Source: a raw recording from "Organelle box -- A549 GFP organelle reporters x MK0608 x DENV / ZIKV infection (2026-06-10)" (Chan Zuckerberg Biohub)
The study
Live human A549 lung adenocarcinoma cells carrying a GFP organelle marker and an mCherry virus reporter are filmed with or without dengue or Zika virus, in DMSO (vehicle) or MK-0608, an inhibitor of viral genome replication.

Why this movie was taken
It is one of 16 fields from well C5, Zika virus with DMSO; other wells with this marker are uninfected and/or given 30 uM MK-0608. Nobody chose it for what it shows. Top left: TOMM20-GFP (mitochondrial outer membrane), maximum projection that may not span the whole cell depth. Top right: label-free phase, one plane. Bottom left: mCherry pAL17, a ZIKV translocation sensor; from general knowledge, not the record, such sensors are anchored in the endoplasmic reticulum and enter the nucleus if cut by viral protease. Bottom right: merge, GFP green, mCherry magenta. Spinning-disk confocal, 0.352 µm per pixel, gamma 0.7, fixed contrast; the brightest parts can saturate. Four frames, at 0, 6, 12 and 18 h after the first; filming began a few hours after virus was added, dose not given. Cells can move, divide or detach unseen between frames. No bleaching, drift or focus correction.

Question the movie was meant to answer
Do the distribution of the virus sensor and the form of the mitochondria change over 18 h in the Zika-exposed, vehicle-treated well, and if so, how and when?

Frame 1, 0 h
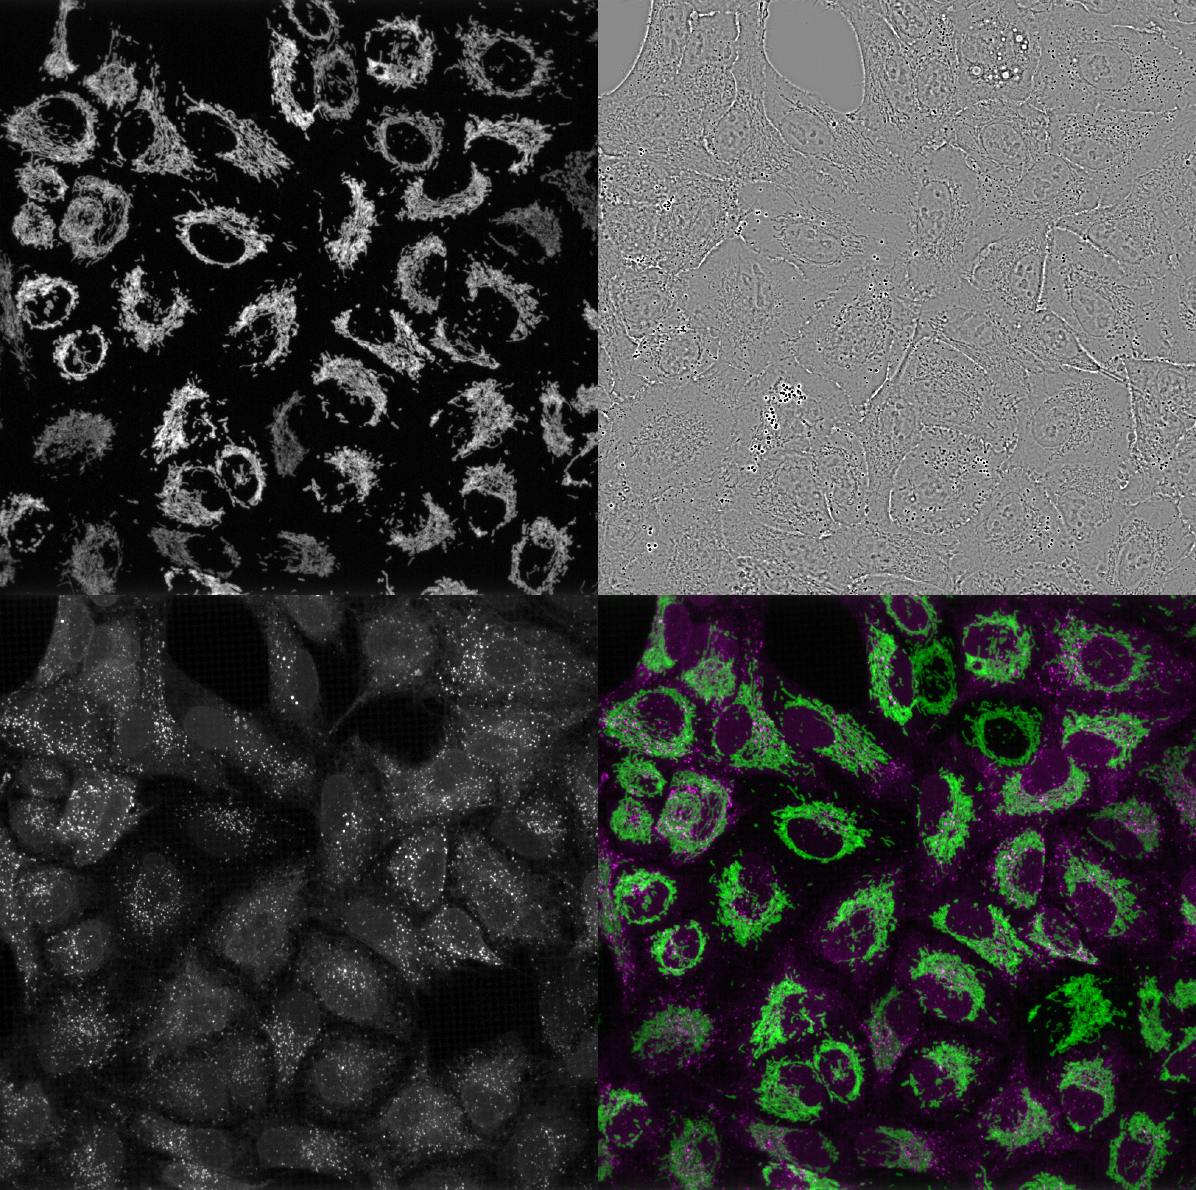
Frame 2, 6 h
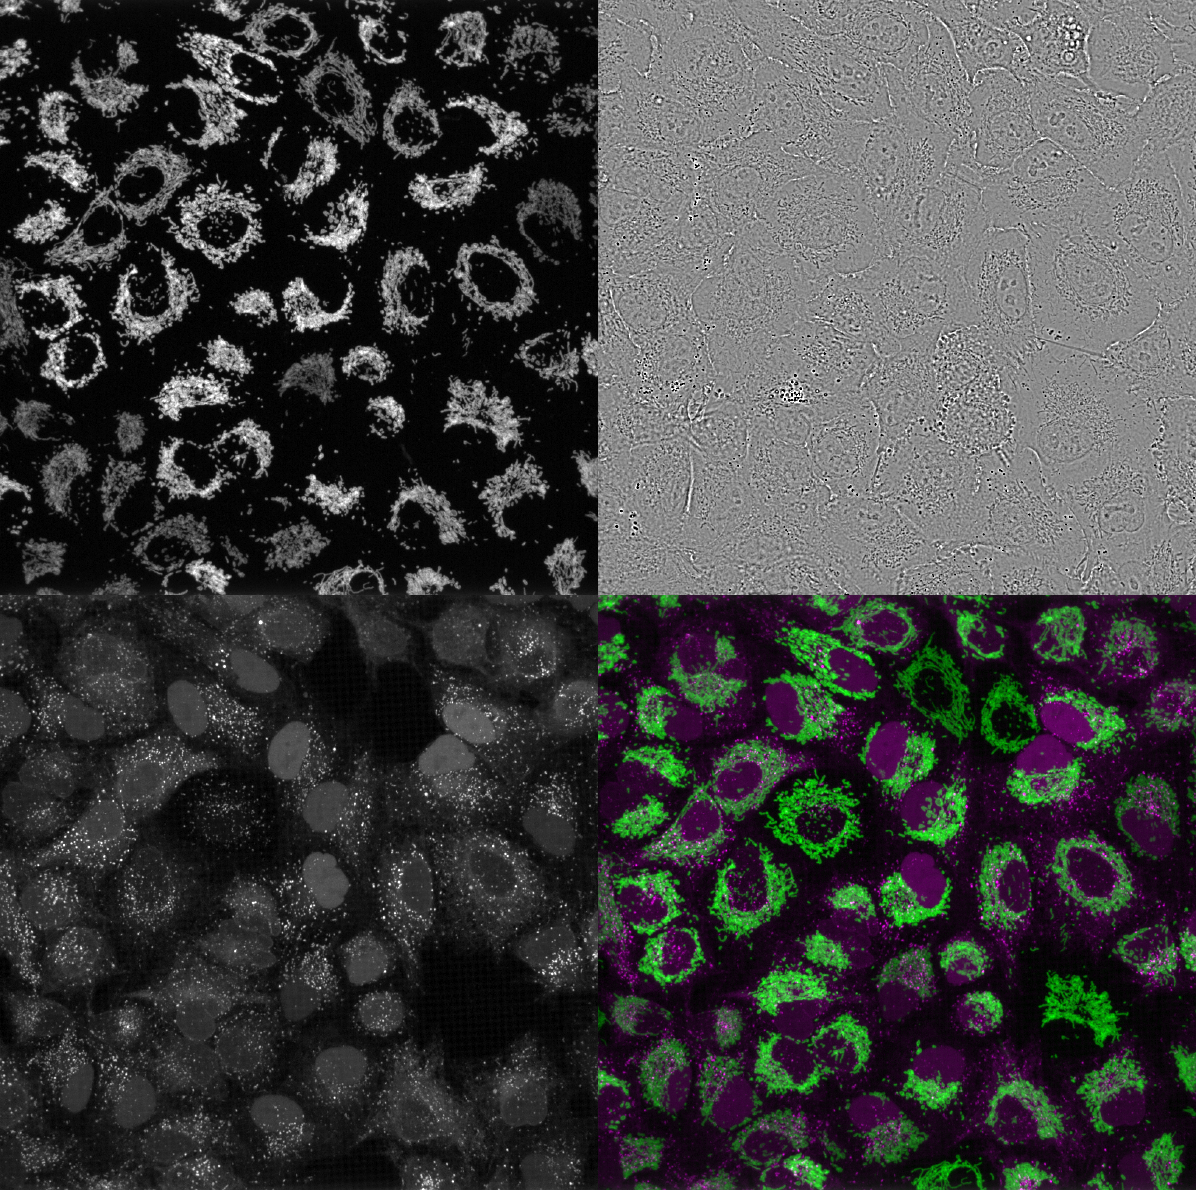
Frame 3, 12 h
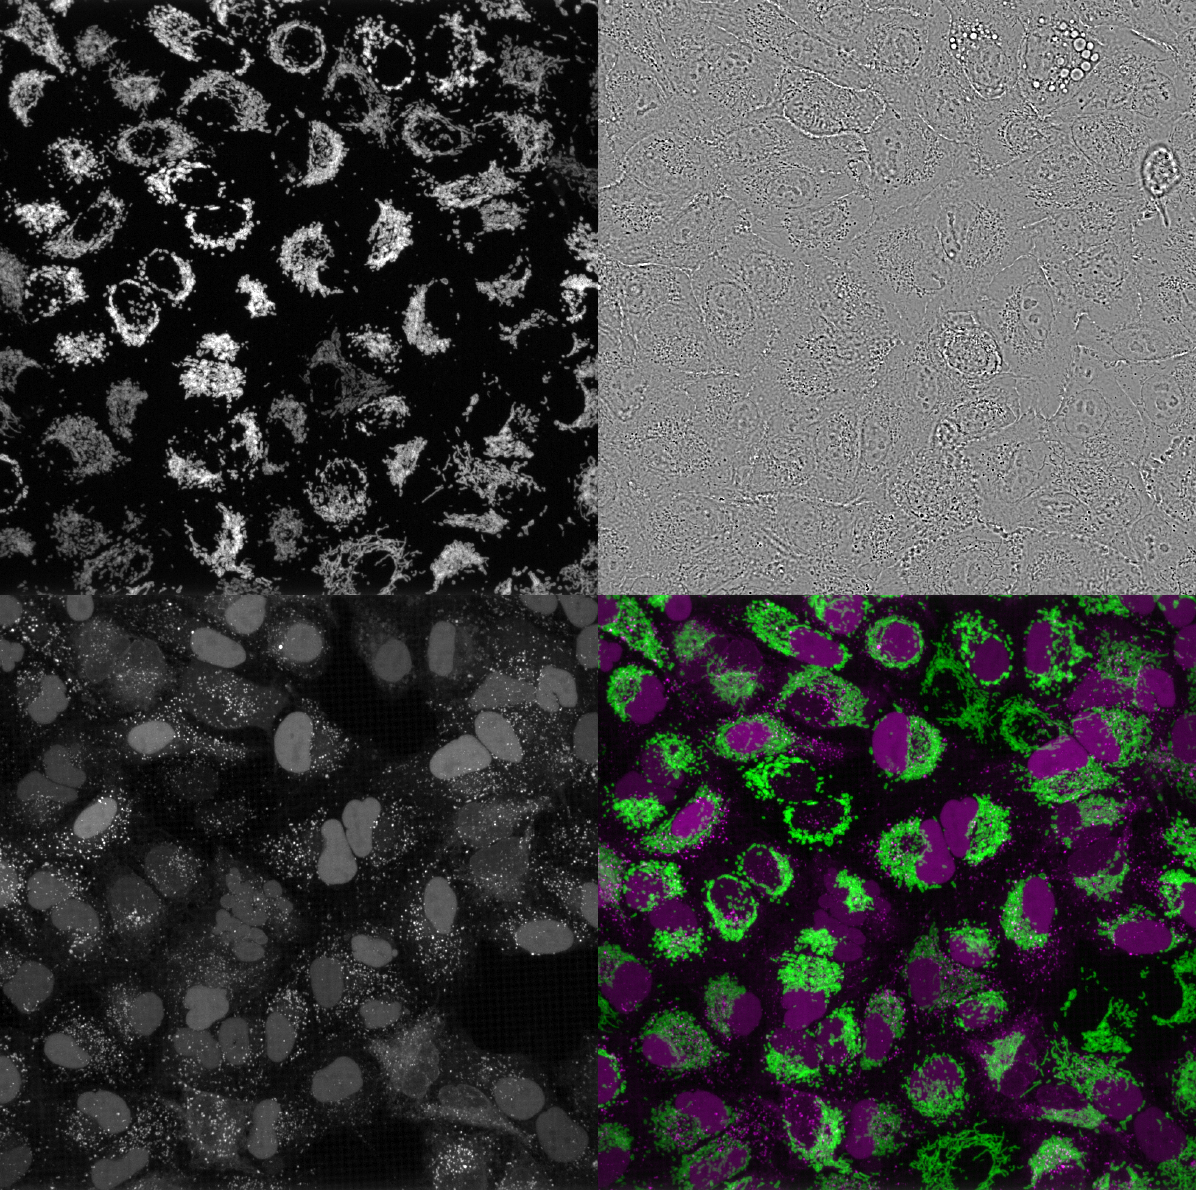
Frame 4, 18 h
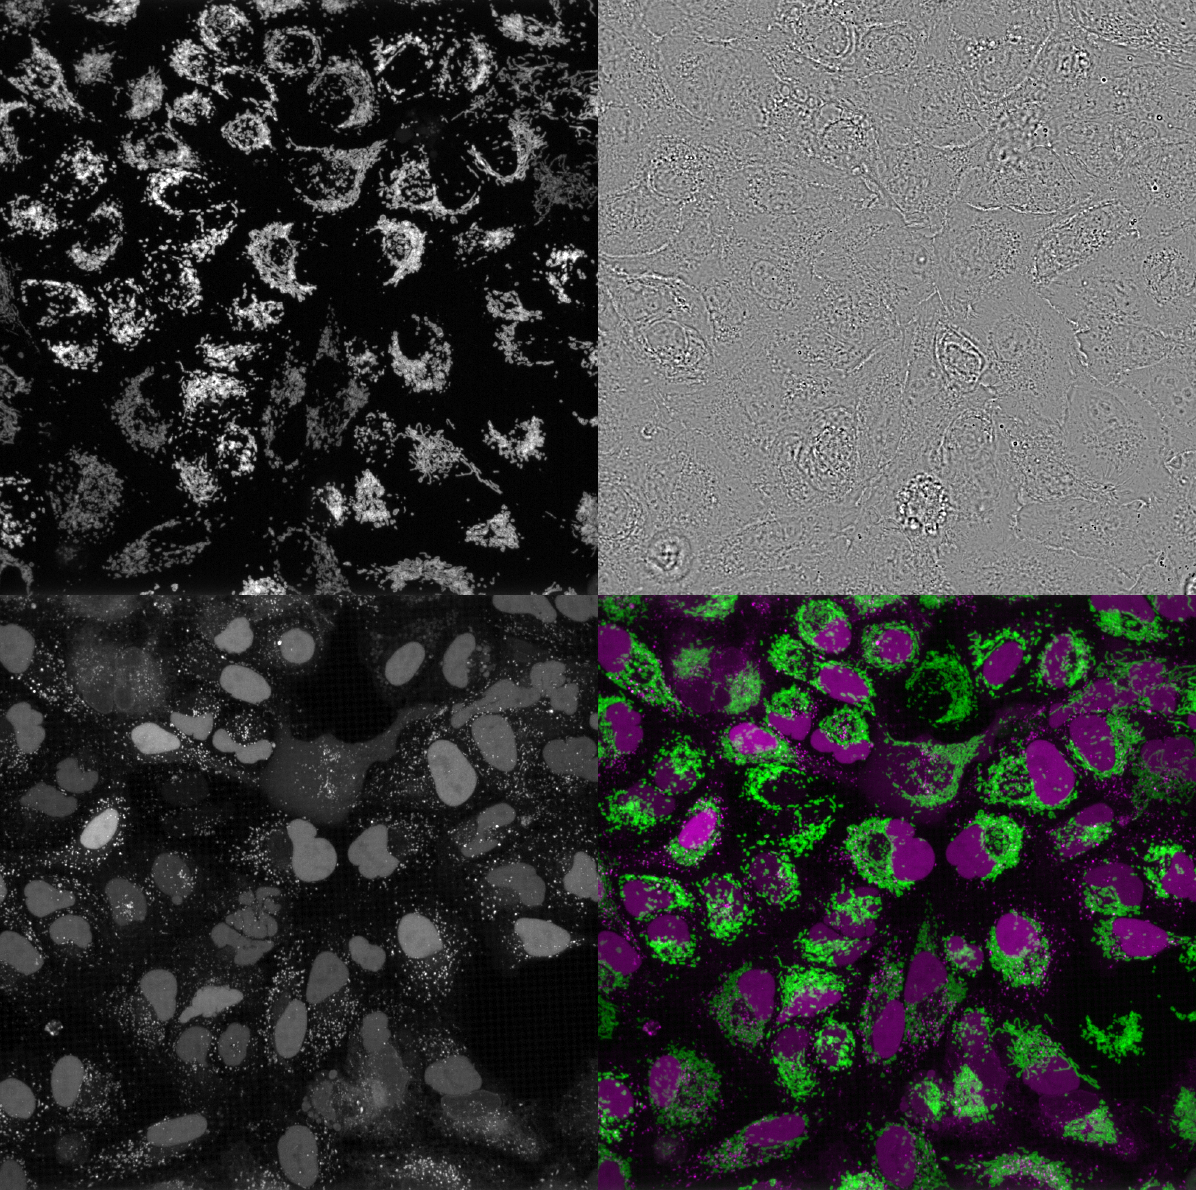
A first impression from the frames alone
Mitochondria ring a hollow facing a notched nucleus, and the hollow keeps sensor haze after most cytoplasm has lost it. Seen: at 12 h and more clearly at 18 h, TOMM20-marked mitochondria surround a hollow beside an indented, sensor-filled nucleus, and a faint sensor patch stays in the hollow while the surrounding cytoplasm is nearly empty. Known: Zika gathers ER into a perinuclear replication compartment. Inference: the compartment pushes mitochondria and nucleus aside. The retained sensor is unexpected, because a protease-rich compartment should cut its sensor. Dense membrane may simply hold more newly made sensor, or sensor there may be shielded from cleavage. A Golgi/centrosome zone free of mitochondria is the main alternative.

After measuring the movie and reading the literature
Ringed pocket dents nucleus in Zika-exposed cells
In 12 of 85 sensor-positive nuclei from one Zika-exposed well, mitochondria ringed a pocket facing a dent in the nucleus and faint uncut virus-sensor signal lingered there, which fits a viral compartment with a bean-shaped nucleus already described in fixed cells, though no viral or membrane marker was imaged.

Main limits first: no ER, viral or Golgi marker and no z-stack was available, uninfected nuclei could not be counted by the same rule, and the comparison that could be run, 12 of 85 translocated nuclei in Zika+DMSO against 0 of 18 with MK-0608, is not significant (about p 0.09).

Zika virus rebuilds the host endoplasmic reticulum (ER) into a compartment beside the nucleus. The first reader noticed, in two neighbouring A549 cells, mitochondria circling a hollow that faces a notched nucleus, with faint sensor left there. Most of this is seen. At 18 h the left cell's hollow is nearly free of TOMM20 at its centre, with a ring peaking 6-8 µm out; the right cell's is smaller and less empty. Both nuclei are notched, and the arrangement is visible at 12 h. The residual haze is a flat plateau of about 0.045 on the hollow side of the left nucleus against 0.007-0.008 on its other side, unlike blur from a bright nucleus. A nuclear edge at another depth, overlaid by projection, is not excluded.

Two parts need correcting. The haze is not specific to the hollow: in the left cell it is equal beneath the ring, and over 42 detected hollows it is only modestly higher inside (26 of 42 above 1.1-fold). Nor is it held: it falls from about 0.06 at 12 h to 0.03-0.04 at 18 h.

The triad of hollow, facing notch and one-sided haze occurs in 4 of 35, 6 of 22 and 2 of 28 translocated nuclei of three fields of one well, so it is a minority pattern, by a rule that both misses and miscalls some cells. Hollows alone (6 of 18) and notched masks alone (14 of 18) also occur with MK-0608. In 41 notched nuclei haze and mitochondria both favour the notch side (p=0.0005 each), treating nuclei as independent; a simpler version of the test was weak.

The best explanation, about 65%, is a mature viral compartment; its content, any pushing, and the cause of the residue are untested. The nearest paper already reports Zika's toroidal compartment with a 'bean-like' nucleus in SNB-19 cells. In A549, one-sided Zika sites are known, with mitochondria condensed on similar West Nile sites. An ordinary Golgi/centrosome zone is the chief rival.

What is left as new is the residual live sensor beside a presumed protease-rich compartment. It need not mean shielding: dense ER holding newly made sensor predicts the same, although sensors in some ER domains are known to be cut poorly. The experiment's SEC61B wells and original z-stacks would test this.

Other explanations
1. Ordinary Golgi/centrosome zone with few mitochondria (about 20% as sole cause). For: one-sided organelles and ring-like mitochondria in uninfected cells; hollows in 6/18 MK-0608 nuclei. Against: the full triad was 0/18 there and not clearly seen uninfected, though neither control is strong. May coexist with the viral compartment, which forms round the centrosome.
2. Aggresome-like form of the viral compartment (described in A549 with ZIKV): compatible with the best explanation and not separable here.
3. Cell-to-cell shape variation or crowding: nuclei are dented for other reasons, e.g. late division or contact. For: many notched masks with MK-0608. Against: haze and mitochondria align with the notch; alignment was not found in MK-0608, but with 5 nuclei.
4. Haze as out-of-focus nucleus or thin nuclear overhang (about 8%). Against: flat plateau, 5-6 fold one-sidedness, end at the outer mitochondrial edge. Overhang at another depth is not excluded without z-stacks.
5. Haze as cut cytosolic sensor or autofluorescence (about 10% for haze alone): cytosol should not stop at the organelle zone; autofluorescence has no control channel.
6. Protection from cleavage inside the compartment (about 7%): not needed; no ER reference to normalise.

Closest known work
Nearest: PMC8699624 (opened): ZIKV in SNB-19 cells; ER gathers into a toroidal or spherical viroplasm beside the nucleus in 79% of infected cells at 24 h, and the nucleus is 'typically distorted into a concave bean-like shape adjacent to the viroplasm'. Same: site, notch, timing. Differs: glioma line; passages read do not mention mitochondria or a protease sensor. Left as new: only the live view of the mitochondrial ring and residual sensor.
PMC13288479 (opened): A549; ZIKV replication vesicles cluster on one side of the nucleus at the MTOC in about 80% of infected cells by 24 h, with a vimentin cage; mitochondria condense with the cluster (shown for West Nile virus, 30 h). Differs: fixed; colocalisation rather than a ring round a hollow, which is not identical to what is seen here; notch not in passages read.
PMC5915449 (opened): EM in Vero; mitochondria close to perinuclear ZIKV factories. No sensor.
PMC10754076 (opened): live ZIKV ER clusters converge into a perinuclear main compartment; no sensor or notch in passages read.
PMC13517270 (opened): NS3 alone makes a smaller compartment; restates the toroidal ZIKV compartment with centrosome core and associated Golgi.
PMC9640912 (opened): live ER-anchored protease sensor moving to the nucleus with DENV; perinuclear signal of a separate ER marker rises. Residual uncut sensor in a compartment not seen in passages read.
PMC12336820 (opened): sensors in ER sheets are cut by DENV protease, those in tubules poorly, a precedent for uncut sensor in some ER domains.

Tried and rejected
- Haze excluded from mitochondria as a rule: pixel correlation is positive, rejected.
- Haze as nuclear glare: far-side profile argues against it.
- First centre for the right hollow (406,250) lay on mitochondria; re-centred by TOMM20 minimum. The 'right hollow' angular profile of a check is off-axis and not used.
- Earlier by-eye count, 8-10 of 22 pre-selected notched nuclei, is replaced by 12 of 85 from one rule.
- Nuclear solidity as a treatment comparison: masks merge nuclei in MK-0608 and fail in uninfected, not used.
- A check failed with a software error; a check is the same test corrected.
- Artefacts: drift and focus do not matter to relations within one frame; hollow and haze are far below saturation. Maximum projection could fill, not create, a TOMM20 hollow if it spans the cell; if it does not, mitochondria above or below could be missed and a hollow appear emptier than it is. Projection could also overlay an out-of-plane nuclear edge on the hollow. No averaging was applied to the raw frames by me; the percentile filter (7-9 px, 2.5-3.2 µm) smooths edges but cannot make the one-sided difference.

